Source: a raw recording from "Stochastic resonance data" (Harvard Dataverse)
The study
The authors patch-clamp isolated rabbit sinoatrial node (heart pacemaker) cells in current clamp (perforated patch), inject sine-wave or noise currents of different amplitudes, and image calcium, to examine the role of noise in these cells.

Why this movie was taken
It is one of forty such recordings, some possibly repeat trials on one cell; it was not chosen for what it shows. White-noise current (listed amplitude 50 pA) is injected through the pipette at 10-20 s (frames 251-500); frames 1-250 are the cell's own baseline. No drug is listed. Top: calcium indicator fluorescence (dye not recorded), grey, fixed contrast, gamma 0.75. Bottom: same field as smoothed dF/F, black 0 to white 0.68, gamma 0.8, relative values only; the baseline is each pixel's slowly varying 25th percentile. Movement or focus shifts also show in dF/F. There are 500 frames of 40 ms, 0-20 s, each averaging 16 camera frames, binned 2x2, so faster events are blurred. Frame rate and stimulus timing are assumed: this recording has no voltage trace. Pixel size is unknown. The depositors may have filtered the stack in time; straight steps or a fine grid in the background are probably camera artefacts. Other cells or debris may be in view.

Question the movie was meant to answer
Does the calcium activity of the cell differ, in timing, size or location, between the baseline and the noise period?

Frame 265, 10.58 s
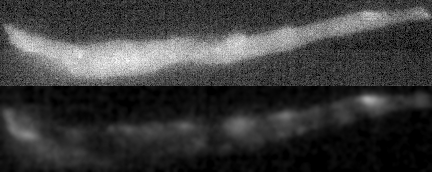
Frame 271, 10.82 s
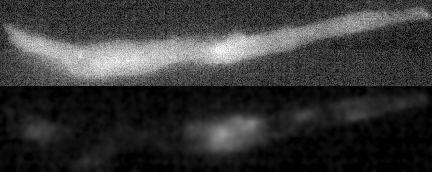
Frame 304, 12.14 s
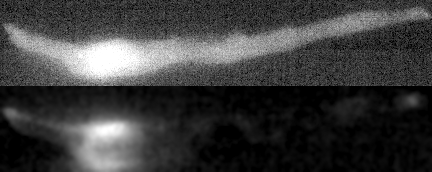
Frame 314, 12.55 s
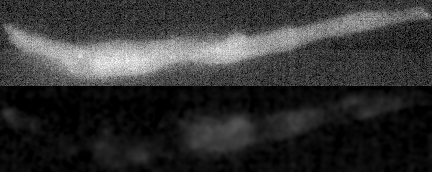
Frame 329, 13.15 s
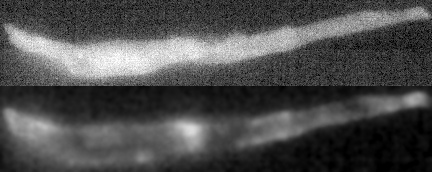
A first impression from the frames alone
A flickering, apparently non-firing cell switches to irregular whole-cell calcium rises about 0.6 s into the assumed noise period. Seen: baseline frames show scattered releases and weak partial rises. From 10.58-10.62 s calcium repeatedly rises from tip to tip within 1-3 frames, and this lasts to the end. From the notes: no baseline frame exceeds about 55% recruited area, against 78-100% for fifteen later rises. Known: a tip-to-tip rise this fast fits depolarisation and L-type entry better than one calcium wave. Inference: noise may push a cell with active local release but too little drive over threshold, a rescue of a dormant cell. Three cells already beating under the same listed current showed no such switch, so the starting state may matter.

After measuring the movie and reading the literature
Noise current appears to wake a quiet cell
In one recording, a heart pacemaker cell that showed mostly small calcium flickers began making irregular whole-cell calcium rises about 0.6 s after noise current was due to start, with timing that partly matches other cells given noise; its voltage was not recorded, and its study already reports that noise wakes such cells.

What cannot be tested comes first: this recording has no voltage trace, stimulus log or sham period, and all five other movies opened were already beating, so the switch is seen in one cell of one.

The switch itself is real. For ten seconds the cell flickers with small local calcium releases and two weak broader rises (frames 12 and 148). It then makes irregular rises that fill the cell: 2 events in the first half, 19 in the second, 14 of them large. A change-point test given no onset time lands at frame 262, about half a second after noise is assumed to start. Eight of the 14 large rises appear along the whole cell within one 40 ms frame, as expected if the membrane depolarises everywhere at once; four are slower. Extra time blurring does not give baseline activity this synchrony, and drift or camera steps do not explain it.

The reader's ceiling of 55% recruited area in baseline depends on threshold: frames 145-147 cover 42%, 61% or 95% of the cell at three thresholds, and frame 12 is fairly fast. The cell was nearly quiet, not silent.

Did the current cause it? If the same noise trace was played in several recordings, their calcium rises should line up. Against beat-shuffled controls, 609's upstrokes match 4 of 5 other recordings during noise (all five pooled, p 0.001) and 0 of 5 in baseline (pooled p 0.97). Four cautions: I saw the match by eye before testing; counting coincident peaks gives only 2 of 5 borderline matches; one match, 615, is a nearly regular cell; and beating pair 605-603 matches weakly even in baseline (p 0.049). I take this as good, not decisive, evidence that the current drove the rises.

Are they action potentials? Probably some are, but that is inferred. Event sizes form a continuum, and beating cell 610 shows small failed rises at nearly the times of four of 609's rises. A mixture of action potentials and graded subthreshold calcium entry fits best. That the starting state decides the response is untested.

The finding is not new. The source paper, which I opened, reports that noise awakens dormant rabbit sinoatrial cells under this protocol, with voltage and calcium recorded together. What remains is a hint that one noise waveform was reused, so recordings share calcium timing; I found this stated neither in the passages read nor in my searches.

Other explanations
1. Graded subthreshold voltage-following without full action potentials (20-25%). For: peak sizes (0.10-0.48) and one-frame rises (0.05-0.28) over 24 noise-period events form a continuum, not two groups; beating cell 610 shows small failed rises at frames 346, 352, 363, 371, almost when 609 rises (345, 352, 363, 369); 609's peaks are smaller than partner beats of 0.8-2.7 (weak; dye and background differ). Against: 8 of 14 large rises fill the cell within a frame; the paper says noise-triggered APs in dormant cells vary in size. A mixture is likely.
2. Spontaneous switch or slow intermittent firing (about 7%). For: 2 weak baseline events, one fairly fast (frame 12); no sham. Against: onset time, and timing shared with other recordings.
3. Calcium waves or stronger local release only (under 5%). For: local hot spots also grow (segment-frames with excess above 0.25: 1.0% to 4.3%) and 4 of 14 large rises are slower. Against: the synchronous 8.
4. Motion, focus, camera step, averaging or dF/F baseline (under 2%). Against: checks.

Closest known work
PMC13174630 (opened; source paper): same preparation, protocol and result, with voltage proof; 609 differs only in having calcium alone. Left as new: only the hint that calcium timing is shared between recordings because one noise waveform was reused.
Not opened, abstracts only: PMC8063038 and PMC8997967 (dormant guinea-pig and mouse cells restored by beta-adrenergic drive, not noise); PMC4985147 (external noise enhances firing in mouse sensory neurons); PMC3475656 (repeated fluctuating current gives reliable spike times in cortical neurons - the same principle as the timing match, different cell). No sinoatrial equivalent of the timing match appeared in my searches.

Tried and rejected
Duplicated frames, drift and camera step as cause. Time-averaging as source of synchrony. The 55% ceiling as a fixed fact. Two separate size classes of rise: not found. Peak coincidence: 2 of 5 borderline, 3 of 5 null. Whole-trace correlation gave only modest values; the upstroke version was chosen after that. Its circular-shift null was too lenient for quasi-rhythmic traces (605-603 baseline p 0.026, 618-615 noise p 0.021), so it was replaced by beat shuffling.

